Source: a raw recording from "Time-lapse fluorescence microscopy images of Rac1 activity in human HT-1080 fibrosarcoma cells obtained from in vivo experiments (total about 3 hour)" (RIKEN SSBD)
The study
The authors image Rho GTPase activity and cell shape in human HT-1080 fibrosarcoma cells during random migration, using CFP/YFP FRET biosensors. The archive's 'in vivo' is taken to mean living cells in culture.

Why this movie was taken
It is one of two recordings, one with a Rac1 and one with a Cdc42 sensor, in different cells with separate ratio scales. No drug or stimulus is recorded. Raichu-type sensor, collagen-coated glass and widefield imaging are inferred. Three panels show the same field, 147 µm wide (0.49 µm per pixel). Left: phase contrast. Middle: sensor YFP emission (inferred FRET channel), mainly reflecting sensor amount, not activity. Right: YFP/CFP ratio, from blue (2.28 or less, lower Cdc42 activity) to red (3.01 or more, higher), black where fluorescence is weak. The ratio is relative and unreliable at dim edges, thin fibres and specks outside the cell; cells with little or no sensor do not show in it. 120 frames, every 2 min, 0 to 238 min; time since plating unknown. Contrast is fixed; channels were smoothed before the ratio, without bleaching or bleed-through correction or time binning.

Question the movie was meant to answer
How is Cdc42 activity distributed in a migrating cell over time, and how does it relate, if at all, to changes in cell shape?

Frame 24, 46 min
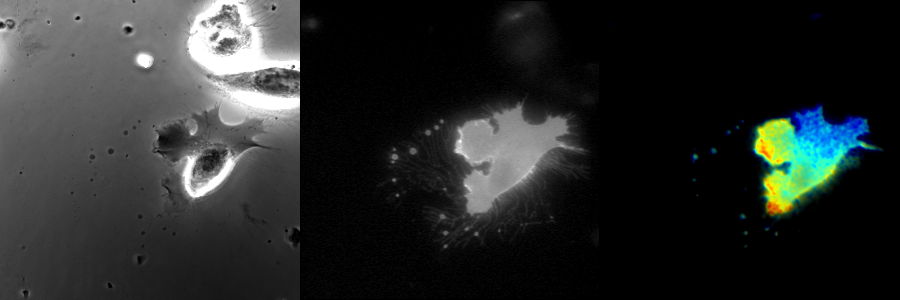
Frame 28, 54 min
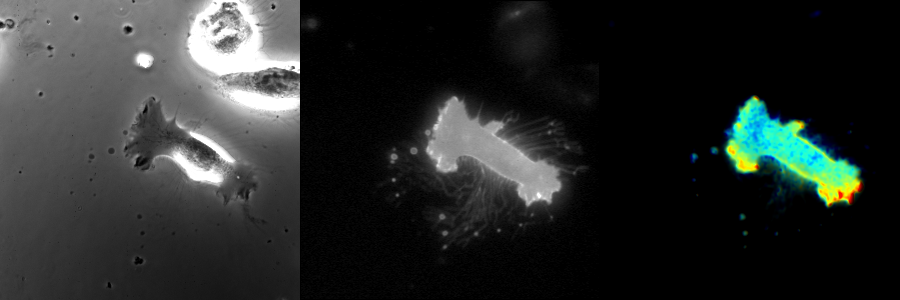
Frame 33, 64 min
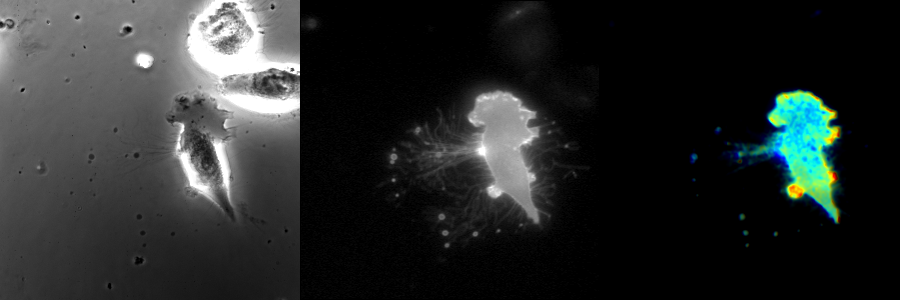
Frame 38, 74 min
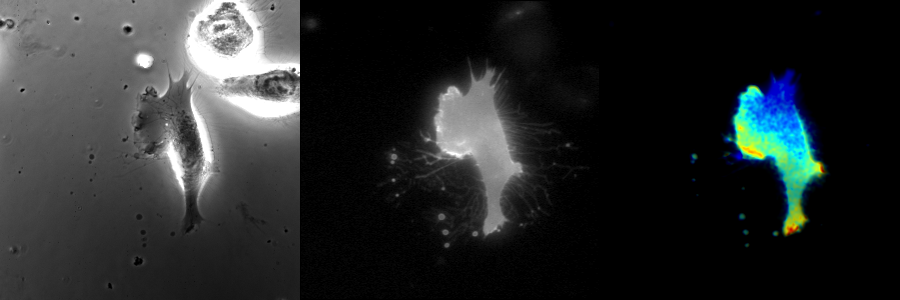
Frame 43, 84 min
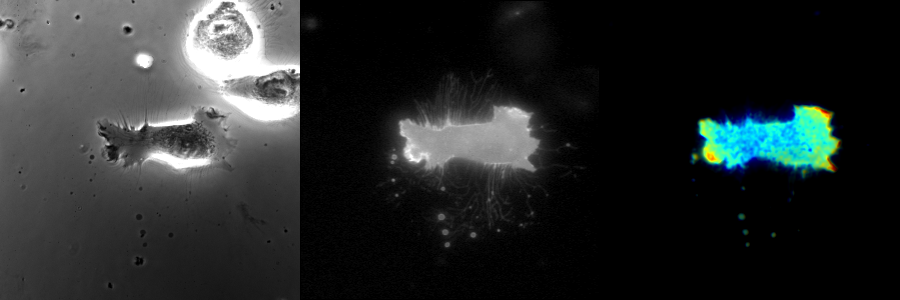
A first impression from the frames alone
Failing lamellae become broad, uniform low-Cdc42 domains with a fairly distinct border, often below the cell-body ratio. At 46, 74 and 190 min the low ratio fills the whole spread lamella, while the rest of the cell is clearly higher across a narrow transition. Simple loss of activation at the membrane would be expected to lower the rim toward body level. A large domain below body level suggests regional GAP or GDI activity, or a bistable switch (inference). Other thin lamellae read high, so thinness alone does not explain it, though uncorrected background could contribute.

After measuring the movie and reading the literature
Low-Cdc42 lamella domains are mostly position bias
In one crawling cancer cell, parts about to be pulled back do carry a slightly weaker Cdc42 signal, but most cases where they seemed to fall clearly below the cell body came from a fixed tilt in the signal ratio across the picture.

First, what could not be tested: there is one cell, no raw CFP, no flat-field image and no GTPase-dead sensor. The field tilt is inferred from the movie itself, and no mechanism was tested.

When this HT-1080 cell extends a lamella, its Cdc42 ratio starts high and runs down. The first reader saw late stages, broad blue lamellae at 46, 74, 148 and 190 min that looked lower than the cell body, and suggested regional inactivation or a bistable switch. The blue is in the pixels: raw lamella minus body is -0.11, -0.11, -0.06 at 150 min (-0.04 at 148) and -0.04. But all lie toward the top or upper right.

That side reads low whatever the cell does. After allowing for motion, a fixed within-cell gradient of +0.0015 per pixel downwards remains. The whole cell's mean ratio changes by +0.0016 per pixel as it moves down the field, and dim material outside the cell follows the trend, though some specks do not. Old interior membrane alone gives the same slope. A static imaging tilt is the simplest reading; a real response to the fixed neighbours is less likely but not excluded. Similar shading bias in Cdc42 ratio images is described in PMC8418531.

Counting events is decisive. Of 109 patches about to be lost, 16 were clearly below the core in the raw ratio, all 16 among 60 top patches and none among 49 bottom ones. Corrected, 5 of 109 remain, 2 top and 3 bottom. Of the four cited lamellae, those at 148-150 and 190 min are no longer below the body; those at 46 and 74 min stay lower by about 0.05, roughly half, and the field-plus-age model does not fully explain them. The clear step at 46 min is about 15 um wide and divides newborn from older membrane; four of eight profiles show no step.

A graded loss survives. New membrane reads about 0.14 high and is level within about 8 min, at matched brightness too. At matched age and brightness, membrane lost in the next frame is 0.03-0.055 lower than membrane kept, in 13 of 16, 23 of 31 and 37 of 52 frames. At 2 min sampling the order of retraction and inactivation is unresolved. Against my reading, correction deepens a few low domains, notably frames 6, 32 and 44.

The nearest opened paper, PMC4669460, already reports Cdc42 inactivation with retraction in these cells; PMC4766498 finds the opposite in REF52 fibroblasts. Kunida 2012 was not available. A switch or GAP zone is not supported; this movie needs field correction before spatial comparison.

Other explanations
Regional GAP/GDI suppression or bistable switch. For: residual deficits at 46 and 74 min; four corrected below-core lost patches of 68 (frames 6, 32, 44, 92), frame 44 not dimmer than core; a two-component fit at 46 min survives correction. Against: 64 of 68 patches are not clearly below core; decline is graded; 4 of 8 profiles prefer no step; the 46 min step separates newborn (mean age 2.7 frames) from older membrane (5.6). No perturbation or dead sensor can be run here. About 5%.

Real low Cdc42 facing the neighbours (upper right). For: neighbours never leave, so geometry cannot separate the two; the x-slope of the within-cell gradient was smaller in the last third. Against: whole-cell mean and material outside the cell share the tilt; the y-slope is similar in all thirds. About 7%.

CFP background, bleed-through or thickness. For: adding 1/YFP raises cross-validated R2 from 0.67 to 0.71; three of four named lamellae are dimmer than body by 0.10-0.13 YFP and the fourth by 0.06; in-cell y-slope is 0.183 per 100 px at YFP 0.35-0.45 and 0.149 at 0.6-0.7, so part of the tilt may be additive. Against: the deficit of lost patches does not correlate with relative YFP (r about 0), and the lost-kept difference persists at matched YFP. Likely a contributor.

Bleaching or drift: median ratio is non-monotonic (2.55-2.66) and cannot make within-frame domains.

CFP-YFP motion between exposures: the outer 4 px are excluded; not testable without raw channels.

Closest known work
Nearest: PMC4669460 (opened, opening section and passages; Yamao 2015). Same: HT-1080, Raichu-Cdc42, collagen; activation follows protrusion and inactivation follows retraction, 11 Cdc42 cells. Differs: edge-marker analysis. Left as new here: only a description of the age decay and a small age- and brightness-matched deficit before membrane loss, in one cell; not a new principle.

PMC2573959 (opened, passages; Tsukada 2008): HT1080, Raichu-Cdc42; morphology change precedes Cdc42/Rac1 by 6-8 min; a local Rac1 fall before a large retraction. Differs: edge segments; that fall is shown for Rac1.

PMC4766498 (opened, passages; Martin 2016): in REF52 fibroblasts Cdc42 stays active through stalling and retraction, which speaks against a general rule; a T17N mutant sensor gave a flat ratio.

PMC8418531 (opened, passages; 2021): a 'shade-like bias from the bottom-left to the top-right' in Cdc42 ratio images, and shading correction with dye images. Same class of artefact, but there mainly outside or at the very edge of the cell; here it is in the interior too.

PMC10881163 (not opened; abstract opening only): Cdc42 active at the keratinocyte trailing edge.

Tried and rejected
Location map of frame-centred residuals: gave only half the tilt (0.0008/px), since subtracting each frame's median removes part of a positional trend; replaced by checks. Fixed specks alone: many are clipped at 2.28 and some lower-right ones contradict the trend (2.28 at [230,213] and [198,230]; 2.32 at [228,164]), so they are weak support. Two-component mixtures: favour two groups whenever fresh high lamellae exist. Bleaching: non-monotonic.

Not blind: the corrected measurement still detects below-core patches at frames 6, 32, 44 and 92, three of the five >=50 um2 on the bottom half where raw found none, and the low-high contrast at 46 min (-0.21).

Limits: the a check and 33 quadratic field was fitted to all frames after the 12th, including the targets; a check's four-frame comparison left neighbours out. Frame 6's domain is only partly lost (58% occupied after one frame). Could processing have produced it? Channel smoothing before the ratio broadens borders slightly; the fixed colour range clips low values at 2.28; the uncorrected tilt does produce the domains at 148-150 and 190 min. There was no time averaging or projection.

